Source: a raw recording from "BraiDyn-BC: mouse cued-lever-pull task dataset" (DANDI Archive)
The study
25 mice were imaged over 15 sessions while water-restricted and head-fixed, learning to pull a lever with the right forelimb within 1 s of a tone and hold it for water. The collection links cortex-wide activity to movement and behavioural change.

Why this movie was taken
One of many sessions, training day 13 of 15 (44 of 175 trials rewarded); the excerpt was not chosen for its content. Awake female VGluT1-Cre::Ai162 mouse VG1-GC#130, 214 days old; GCaMP6s in excitatory neurons reports population calcium, not single cells. Dorsal cortex through intact skull; olfactory bulbs top, visual cortex bottom, left hemisphere left. Left panel: blue-excited fluorescence, fixed contrast. Right: blue minus violet dF/F against each pixel's 25th percentile in the clip, -5.1% (black) to +33.0% (white); some vessel signal remains. Runs 0-59.4 s, 199 frames, about 0.3 s apart, each averaging 9 raw frames, so brief events blur. Scale not recorded. Tones (0.2 s): missed at 3.8, 11.9, 20.5, 31.0, 35.5, 39.7, 46.9 s; successful at 54.2 s; water 54.7 s. Lever pulls: 6.9-7.8, 15.4-16.8 (intermittent), 21.5-24.8, 25.5, 27.0, 42.5-43.5, 48.7-48.9, 50.3, 54.7-55.0, 55.6-56.8, 58.8 s. Licks: 15.4-15.9, 54.7-55.0 s.

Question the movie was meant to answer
Does activity across dorsal cortex change around tones, lever pulls, licking or water, and if so where and when?

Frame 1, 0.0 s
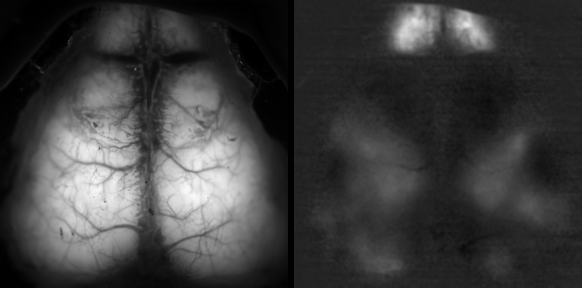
The excitatory neurons of dorsal cortex work as linked bilateral networks: frontal motor areas plan and drive the forelimb, somatosensory areas behind and lateral to them receive touch and body feedback, and visual and retrosplenial areas lie posteriorly. Thalamic, callosal and neuromodulatory inputs couple these regions, so a tone, a pull or water could engage one area or much of the cortex. When neurons spike, calcium enters and GCaMP6s brightens, with a decay of around a second; each spot pools many cells and their neuropil. The task tests whether a thirsty mouse's tone-to-pull-to-water sequence recruits these areas, with left motor and forelimb cortex controlling the working right limb.

No tone, pull or lick has yet been logged and the body-load sensor is at about a fifth of its session average, so this is spontaneous activity in a nearly still animal. Both olfactory bulbs are far above their own low baseline, probably through mitral and tufted cells driven by sniffing or odour, although residual blood signal could contribute. In the cortex, modest elevation (about 6-7%) spans roughly matching bands over somatosensory and parietal areas on both sides, with weaker patches in posterior, probably visual, cortex. Frontal motor cortex and the midline stay low. Such bilateral symmetry fits shared input or callosal coupling at rest, rather than a command to one limb.

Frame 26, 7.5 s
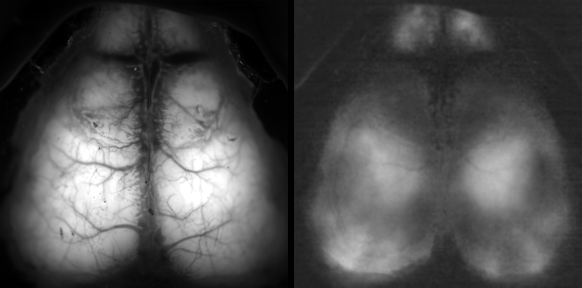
Dorsal cortex passes through several bilateral network states and ends in a strong sensory-cortex response during the first lever pull, which came too late after the missed tone to earn water. Posterior visual areas rise first and then fall quiet. By 3.6 s, medial frontal and retrosplenial cortex are active together along the midline. GCaMP6s rises too slowly for the 3.8 s tone to explain this easily, so it is probably spontaneous or anticipatory. At 5.1 s, only weak medial motor and lateral patches remain.

Somatosensory cortex, probably including limb and trunk areas, is already rising at 6.3 s, before the lever registers at 6.9 s, and more on the right (about 10% against 4%), ipsilateral to the working limb. By 7.5 s both sides are strongly active, about 20%, with posterior visual cortex, while frontal motor cortex rises less. The load sensor averages 2.7 times its session mean over these two seconds, so the whole body moves and not just the right forelimb. That pattern suggests body movement and its sensory feedback, perhaps boosted by arousal, rather than a purely contralateral forelimb command. Preparation could also contribute to the early rise: in another lever-pull task, limb somatosensory cortex was generally the area most informative about an upcoming pull (PMC9671502).

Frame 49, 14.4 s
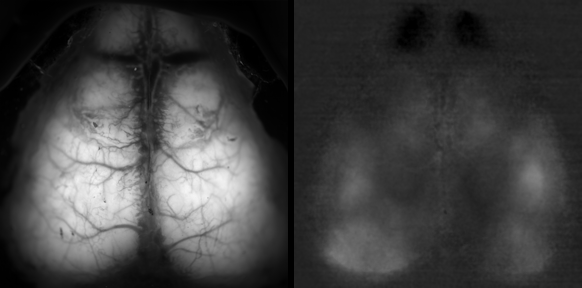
The somatosensory response collapses soon after the pull: by 8.7 s, 0.9 s after release, only a weak right-sided remnant and left posterior visual activity persist. GCaMP6s clears slowly, so firing there probably fell sharply around release.

Without a logged pull, activity then shifts forward. Frontolateral bands appear at 9.9 s, and at 10.5 s frontal motor cortex reaches 12-14% together with paired retrosplenial strips while visual cortex is low. This fades to about 3% by 11.7 s, before the 11.9 s tone. Body load is only 0.3-0.4 of average, so it is internally generated or reflects small face or whisker movements; anticipation is only a guess.

Frontal and lateral cortex rise again to 8-11% at 12.0-12.3 s, with the tone. This could be a tone response, but after the first tone frontal cortex fell instead, so one case proves little. At 13.2 s most of dorsal cortex rises, strongest in both visual areas (about 20%), 1.3 s after the tone; arousal may explain this better than sound alone. By 14.4 s activity narrows to lateral somatosensory patches, probably whisker or face cortex and stronger on the right, plus left visual cortex. Both olfactory bulbs dip below baseline at 10.8 and 14.4 s, out of step with cortex.

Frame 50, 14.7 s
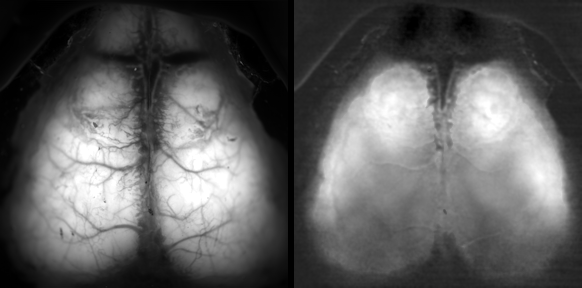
Excitatory neurons across frontal motor cortex fire in a large, synchronous bilateral burst, together with lateral somatosensory cortex, probably its face and whisker areas. In one 0.3 s step the two frontal fields go from near baseline (2%) to about 29% on both sides, and the lateral areas reach about 24% on the left and 30% on the right. Limb, medial frontal and parietal cortex rise less, and visual cortex hardly changes, so the left visual patch no longer stands out. Blood flow usually changes too slowly to explain this jump, and raw GCaMP6s brightens by the same amount.

The burst comes 2.8 s after the missed tone but about 0.7 s before the first logged lick and pull at 15.4 s. Frontal and orofacial engagement therefore fits preparation for, or the start of, a self-initiated lick and pull, and its symmetry suits licking better than a right-limb command alone. In two earlier sessions from this mouse, abrupt bursts with nearly the same layout began within about 0.3 s of licks or pulls. Sharp vessel and bone edges mark a very small brain or head shift, consistent with movement beginning. An abnormal synchronous discharge, reported in some GCaMP6 mouse lines (PMC5604087), remains possible.

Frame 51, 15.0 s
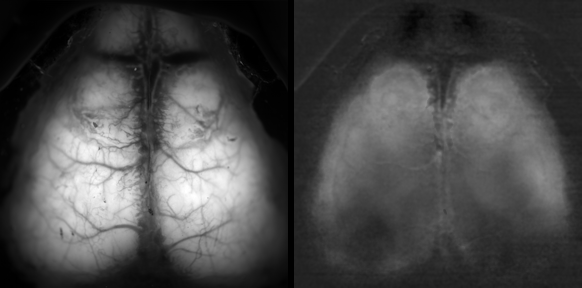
Excitatory neurons in frontal motor and lateral somatosensory cortex abruptly stop their shared burst. Both frontal fields lose about half their signal in one 0.3 s step, from 29 to 14%, and keep only a moderate, symmetrical glow, while raw GCaMP6s fluorescence dims too, so the correction alone did not create the drop. Because GCaMP6s clears slowly, firing probably fell close to silence, and the remaining glow may be mostly calcium and indicator decay. The right lateral patch, probably whisker or face cortex, stays among the strongest, while left visual cortex drops back to around baseline. Synaptic inhibition and spike-driven potassium currents could end such a burst, but neither is visible here.

The fall comes about 0.4 s before the first logged lick and pull, so this activity does not build steadily into the action. That does not rule out a link: in this mouse's earlier sessions, bursts of the same layout at the start of licks or pulls could fade almost as fast. A short preparatory burst, an attempted lick that missed the sensor, and a brief abnormal discharge all remain possible.

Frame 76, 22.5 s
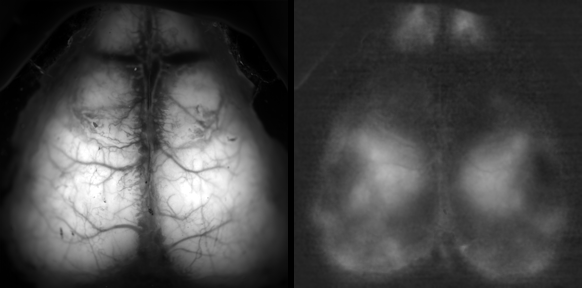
Two more pulls recruit the same bilateral somatosensory network as the first, now the most repeatable response in the movie. From 5% at 15.3 s, limb and trunk cortex climbs through the licks and the intermittent pull to about 21% on both sides at 16.2 s, with a bright focus on the left, perhaps forelimb cortex opposite the working limb. A sharp midline line over the sinus at 15.3-15.9 s is probably residual blood signal. Frontal motor cortex is only moderate (6-9%), which separates the 14.7 s burst from sustained pulling.

By 17.4 s, 0.6 s after release, this activity has collapsed and medial frontal cortex is below its baseline. Cortex stays mostly quiet through 20.1 s, apart from a right lateral patch, probably whisker cortex, at 18.6 s.

Visual and retrosplenial areas rise modestly at 20.7 s, just after the tone, and by 21.3 s a right limb or trunk patch and small frontal foci join, before the lever registers at 21.5 s. The tone may have triggered this, but movement starting before the lever registers fits too. By 22.5 s, with the lever held, both sides respond, now more on the left (about 18% against 15%), so the earlier right bias was not a fixed feature of pulling. The load sensor averages 4.3 times its mean at 22-24 s, so strong bracing and body feedback probably contribute.

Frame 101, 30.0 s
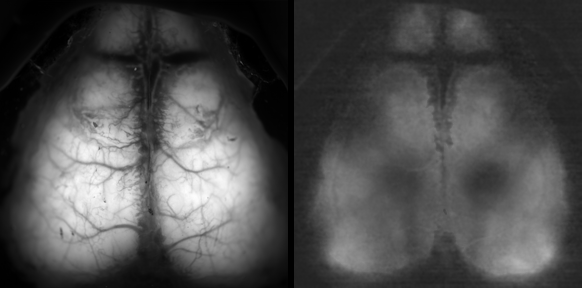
Somatosensory cortex stays engaged through the long, unrewarded hold, then falls quiet after release. At 23.7 s its limb and trunk areas are only slightly weaker than before, still more active on the left, opposite the working limb; body load peaks during this hold, at 4.3 times average. At 24.9 s, just after release, activity is flatter and spread into lateral and posterior cortex. The olfactory bulbs peak over this stretch, about 2 s or more behind limb cortex, perhaps with sniffing. By 26.4 s nearly all of this is gone, and right lateral cortex is below baseline.

The brief pull at 25.5 s leaves no separate limb rise. Around the one at 27.0 s, limb cortex reaches only 7-8% at 27.0-27.3 s, within a rise shared with frontal and lateral areas, and is fading by 27.6 s, when frontolateral bands, probably orofacial and motor, dominate. Body load is below average by then, so movement size or bracing may matter more than lever contact.

At 30.0 s, before the next tone and without a logged pull, medial frontal, lateral and visual cortex rise bilaterally around less active limb and trunk areas, almost the reverse of the holding pattern. Load is half its average, so this is probably a spontaneous, arousal-linked state, though small whisker movements or residual blood signal could contribute.

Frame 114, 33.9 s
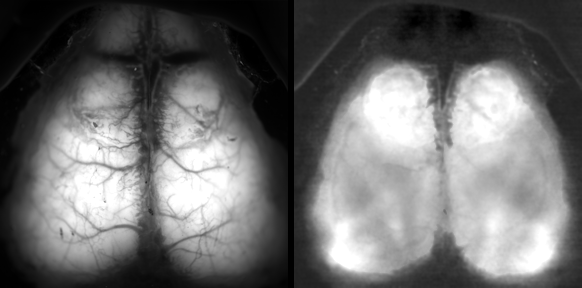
Excitatory neurons across nearly all of dorsal cortex fire in an abrupt, synchronous bilateral burst, broader than the one at 14.7 s. Frontal cortex is already moderately active (about 8% at 33.3 s and 12% at 33.6 s); by 33.9 s frontal motor and posterolateral visual areas reach the top of the range, and raw GCaMP6s brightens too. The olfactory bulbs stay below baseline, so a global light change is unlikely.

No pull or lick is logged nearby and body load is only 0.2 of average, so gross movement is an unlikely cause. An abnormal discharge is possible, but this burst strongly recruits visual cortex and its layout is unlike that at 14.7 s, whereas published epileptiform events in GCaMP6 mice are stereotyped within a recording and typically absent from visual cortex (PMC5604087). Strong arousal, startle or small face movements remain alternatives. Both bursts follow missed tones by nearly 3 s, but not every miss is followed by one.

Earlier, the state seen at 30.0 s grows until 30.3 s, when visual cortex reaches 22-26% on both sides, and then fades within 0.6 s, before the tone at 31.0 s. Limb and trunk cortex is weakly active at 31.2 s, just after the tone. Most surrounding cortex falls below baseline by 31.8 s, perhaps partly through residual blood signal. Frontal and lateral areas then recover, followed by retrosplenial strips.

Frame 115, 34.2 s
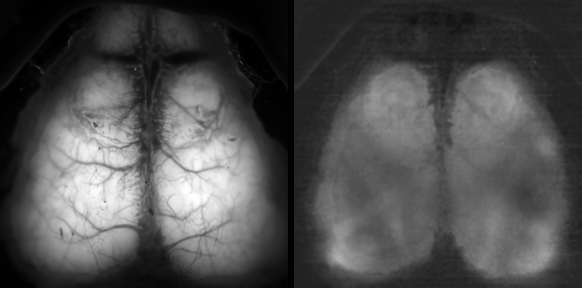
Excitatory neurons across dorsal cortex end their shared burst together, within one 0.3 s step. Frontal motor and posterolateral visual areas lose about half their signal or more, a minimum because they had reached the display ceiling, and raw GCaMP6s dims by a similar proportion. All areas fall at once, with no visible wave, so firing probably stopped almost everywhere together; inhibition and spike-driven potassium currents are plausible but unseen causes. The remaining glow keeps the burst's layout, strongest in frontal and posterolateral visual cortex, while limb and trunk cortex is weaker and a small right lateral focus, perhaps whisker cortex, stands out.

The speed matches the collapse at 15.0 s, although that burst had a different layout, so the two need not share a cause. Both falls look fast for GCaMP6s clearance alone; a burst much shorter than one averaged frame, or the start of blood inflow, could sharpen them. The brain stays essentially still in the image across this step, so movement does not explain the drop. The olfactory bulbs rise slightly toward baseline. No lick or pull is logged, and body load is very low.

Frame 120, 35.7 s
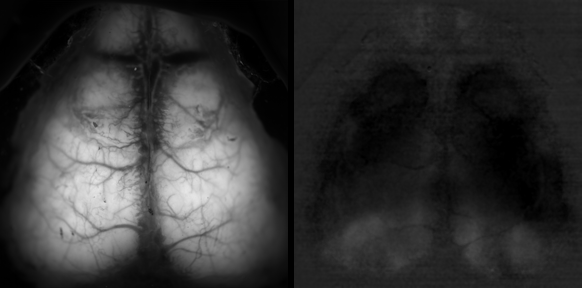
Excitatory neurons fire a second synchronous bilateral burst about 0.9 s after the first, then much of the cortex drops below baseline. Activity is nearly gone by 34.5 s except in right frontal cortex and a right lateral focus, perhaps whisker or face cortex. At 34.8 s frontal and lateral cortex surge to 24-30%, with limb and parietal cortex near 20%, and raw GCaMP6s brightens too. Visual cortex, strongly recruited before, is now relatively spared at 6-9%.

This is therefore a different kind of event from the one at 33.9 s rather than its continuation. It closely repeats the frontolateral layout of 14.7 s, which preceded a lick and pull and, in this mouse's earlier sessions, appears as licks or pulls begin. No action is logged here and average load is below normal, but a very small brain shift accompanies it, as at 14.7 s, so an attempted lick, a face movement or an abortive pull is plausible; an abnormal discharge is not excluded. The olfactory bulbs rise slightly as cortex fades.

The signal has collapsed by 35.4 s, before the 35.5 s tone. At 35.7 s frontal and somatosensory areas are suppressed, probably by post-burst inhibition or potassium currents, though delayed blood inflow could add to it. Visual cortex rises weakly, too close to the tone to assign a cause.

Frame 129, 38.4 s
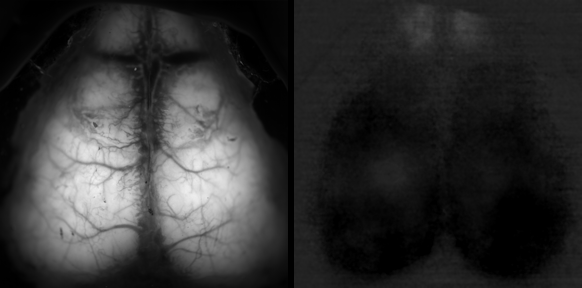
Excitatory neurons go through another large bilateral event, this time centred on posterior cortex, then fall quiet almost everywhere. At 36.0 s, 0.5 s after the missed tone, visual and retrosplenial cortex rise modestly while frontal and somatosensory areas stay suppressed. Visual activity had already started by 35.7 s, so a tone response is possible but unproven. By 36.6 s this has faded, and a lateral focus, probably whisker or face cortex, is active, more strongly on the right.

At 37.2 s visual cortex nears the top of the range, together with retrosplenial, medial frontal and lateral areas, while limb and trunk cortex is spared. No pull is logged. This layout resembles the 30.0 s state, so some bursts may be strong versions of ordinary arousal or movement-linked network activity, which weakens the abnormal-discharge reading.

The event fades by 37.8 s. At 38.4 s most cortex is below baseline, deepest in right visual cortex, from reduced firing and perhaps delayed blood inflow; the olfactory bulbs rebound from a brief dip.

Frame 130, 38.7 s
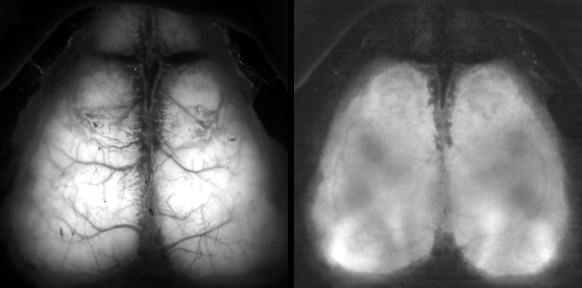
Excitatory neurons across both hemispheres fire another abrupt, synchronous burst, straight out of the widespread suppression at 38.4 s. In one 0.3 s step, nearly all dorsal cortex goes from below baseline to well above it, and raw GCaMP6s brightens too. That is faster than blood flow usually changes, and the olfactory bulbs barely change, which argues against a global light change.

Posterolateral visual areas are strongest, about 25%, with frontal motor and medial cortex near 20%, closely repeating the broad burst at 33.9 s. Paired lateral somatosensory patches, perhaps in whisker or face cortex, are the least recruited, so this burst lacks the lateral focus of the 14.7 and 34.8 s events. Two recurring kinds of burst therefore appear: a frontolateral one that spares visual cortex, and this broad one that includes it. Right visual cortex, the most suppressed area just before, is now among the most active, so recovery from inhibition may have helped synchronise it.

No pull or lick is logged, body load is below average, and the missed tone was 3.2 s earlier. Repetition of one layout leaves an abnormal discharge possible, though published events in GCaMP6 mice are typically absent from visual cortex (PMC5604087); arousal or a small face movement remains possible.

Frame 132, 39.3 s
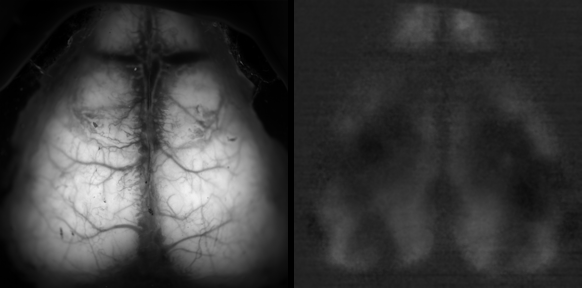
Excitatory neurons across dorsal cortex end this burst together, and within 0.6 s limb, trunk and lateral somatosensory cortex are back to baseline, with patches below it. By 39.0 s the signal has roughly halved in nearly every area while keeping its layout, with posterolateral visual cortex still highest. Raw GCaMP6s dims too, and no wave of decline is visible. By 39.3 s only weak activity remains in frontolateral, medial and posterior visual cortex. The deepest troughs are near the lateral patches that the burst recruited least, so a shared cortex-wide volley probably rose and fell on top of existing local differences.

Inhibition and spike-driven potassium currents could stop the firing. The fall again looks fast for GCaMP6s clearance, so delayed blood inflow may add to it; the brain stays nearly still in the image, so movement does not explain it. The olfactory bulbs rise slightly as cortex fades, perhaps with resumed sniffing. All this precedes the 39.7 s tone, with no logged pull or lick; a brief abnormal discharge remains plausible but unproven.

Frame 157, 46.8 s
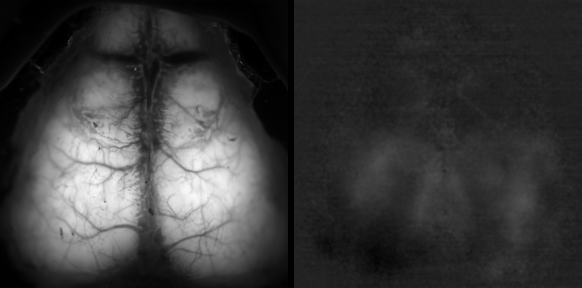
Limb and trunk cortex again responds strongly on both sides during a pull, making this the movie's most consistent movement-linked pattern. First, at 40.5 s, frontal motor and visual cortex lie below baseline. These are areas the 38.7 s burst drove hardest, so post-burst inhibition or blood inflow, which typically lags by a second or two, probably contributes. The tone 0.8 s earlier evokes no visual rise, unlike at 21.3 s, so that rise was not a reliable tone response.

Limb cortex climbs gradually from about 41 s, reaching 8-9% at 41.7 s and 12-14% at 42.0 s, before the lever registers at 42.5 s and while average body load is still low, so preparation may contribute as well as small postural changes. During the pull, at 43.2 s, it reaches 18-19%, with visual cortex moderate and frontal cortex weak, and load rises above average, suggesting body feedback and bracing. At 44.4 s, 0.9 s after release, only a remnant persists; retrosplenial cortex is below baseline and the olfactory bulbs are high, about a second behind limb cortex, perhaps with sniffing. Cortex is then mostly quiet until the next tone.

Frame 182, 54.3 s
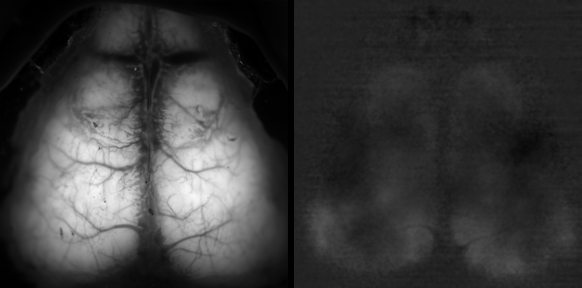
Excitatory neurons in frontal motor and lateral cortex fire another abrupt bilateral burst at 51.0-51.3 s, after two brief pulls have recruited wider cortex. At 48.0 s, 1.1 s after the missed tone, medial frontal, lateral and retrosplenial areas are modestly active, while the olfactory bulbs are below baseline. Around the late 0.2 s pull, frontal and right visual cortex rise first (48.6-48.9 s, to 13-18%), and limb cortex follows to 13-14% at 49.2 s, probably arousal plus body feedback. At 50.4 s, with the second pull, limb cortex reaches only 6-7%, somewhat more on the right.

Frontal cortex then climbs to about 14% at 51.0 s and 26-29% at 51.3 s, with lateral areas near 20% and visual cortex at or below baseline. This repeats the frontolateral layout of 14.7 and 34.8 s. It follows a pull by 0.7-1.0 s with no lick logged, and a very small brain shift accompanies it, so an attempted lick or another face movement is plausible; an abnormal discharge remains possible.

The burst is gone by 51.9 s, and frontal cortex is suppressed for about a second while visual cortex rebounds to about 10% at 52.5 s. Body load is then only 0.1 of average. At 54.3 s, 0.1 s into the tone that will lead to success, frontal and visual cortex are only slightly active, so no strong preparatory state is visible.

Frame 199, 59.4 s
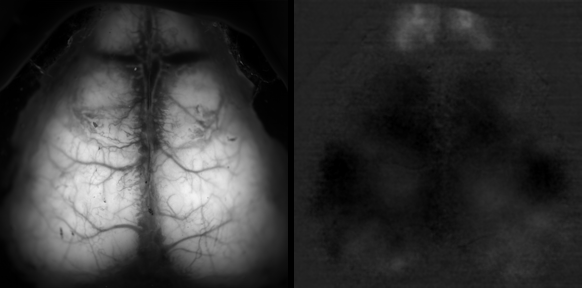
Excitatory neurons across dorsal cortex respond bilaterally to the only rewarded trial, most strongly in limb and trunk cortex. Limb cortex rises from baseline at 54.3 s to 14% at 54.9 s, as pull, lick and water begin together at 54.7 s, and peaks at 20-22% at 55.5 s. At 55.2 s frontolateral and visual areas are also raised. These causes cannot be separated, and a broad rise also followed the unrewarded pull at 48.7 s, while limb cortex was nearly as active during the other unrewarded pulls, so it is not a clear reward signal.

During the second pull, at 56.1 s, frontal activity fades while limb and trunk cortex stays strong, slightly more on the right, again favouring body feedback and bracing over a contralateral command. Body load is above average only in the 56-58 s interval, after the limb peak, so the limb signal is not a simple readout of force. By 57.0 s, just after release, it is weakening, frontal cortex is below baseline and the olfactory bulbs peak, about 1.5 s behind limb cortex, perhaps with sniffing.

Limb activity is nearly gone by 57.6 s. At 58.5 s frontal cortex rises modestly while visual cortex is suppressed. The brief pull at 58.8 s brings only about 4% in limb cortex, and at 59.4 s most cortex is low, so lever movement does not always leave a lasting limb response.

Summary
Excitatory neurons of dorsal cortex work as bilaterally coupled networks, and GCaMP6s reports their pooled calcium with about a second of lag. The most consistent pattern was activity in limb and trunk somatosensory cortex on both sides during sustained pulls (7.5, 16.2, 22.5, 43.2, 55.5 s; about 15-22%), largely gone within about a second of release. Limb activity followed the body-load sensor (correlation 0.74 across 2 s intervals), whereas frontal activity did not. Being bilateral, it probably reflects body feedback and bracing more than a command to the right forelimb, with some preparation where it began before the lever registered. Between pulls, activity shifted among frontal, retrosplenial, lateral and visual areas, mostly at low body load.

Abrupt synchronous bursts interrupted this in two layouts: frontolateral, sparing visual cortex (14.7, 34.8, 51.3 s), and broad, including visual cortex (33.9, 38.7 s). Each had largely faded within about 0.6 s, most leaving cortex below baseline. Smaller visual-centred events came at 30.3 and 37.2 s. The olfactory bulbs followed limb activity by about a second. The rewarded trial (54.2 s) brought a broad bilateral rise by 55.2 s, which narrowed to limb and trunk cortex. By 59.4 s most cortex was quiet.

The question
The movie answers partly. For pulls, yes: limb and trunk cortex rises bilaterally around every sustained one. Brief pulls gave less: 13-14% after 48.7 s, but only 4-8% around 27.0, 50.3 and 58.8 s. The link is not exclusive, since weak limb activity appears at 31.2 s without a logged pull. Tones give no consistent response: visual cortex is active at 21.3 s but low at 40.5 s, both 0.8 s after a missed tone, and averaging all eight tones shows no rise beyond chance. Licking and water cannot be separated from pulling; at 55.2 s all three have just coincided, and the unrewarded pull before 49.2 s also brought a broad rise. One success cannot define a reward response.

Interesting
1. The bursts start in one or two 0.3 s steps. In two earlier sessions from this mouse, abrupt bursts began within about 0.3 s of licks or pulls, most with the frontolateral layout, so that kind may mark an action being started or attempted; here it came 0.7 s before a lick and pull, 0.7-1.0 s after a pull, and once with no logged action. The broad kind had no logged action and low body load. Epileptiform events are known in some GCaMP6 lines but are stereotyped within a recording and typically absent from visual cortex (PMC5604087), which fits the broad kind poorly; they are not excluded. I am confident of the events, unsure of their cause. Full-rate data, face video, and field recordings with control mice would test this.

2. The olfactory bulbs peak about a second after limb cortex, at each sustained pull (correlation about 0.6), and this lag recurs in two earlier sessions of this mouse at 0.6-0.9 s. Their apparent opposition to cortex is partly this delay. Movement-linked sniffing may explain it, though slow residual blood signal could contribute; confidence is moderate. Breathing recordings and the violet channel would test it.

3. Limb responses to a right-forelimb task are bilateral, stronger on the right before the first pull and around the reward but on the left during the long hold. Whole-body bracing could explain this; confidence is moderate. Tracking all limbs, or comparing left- and right-forelimb pulls, would test it.

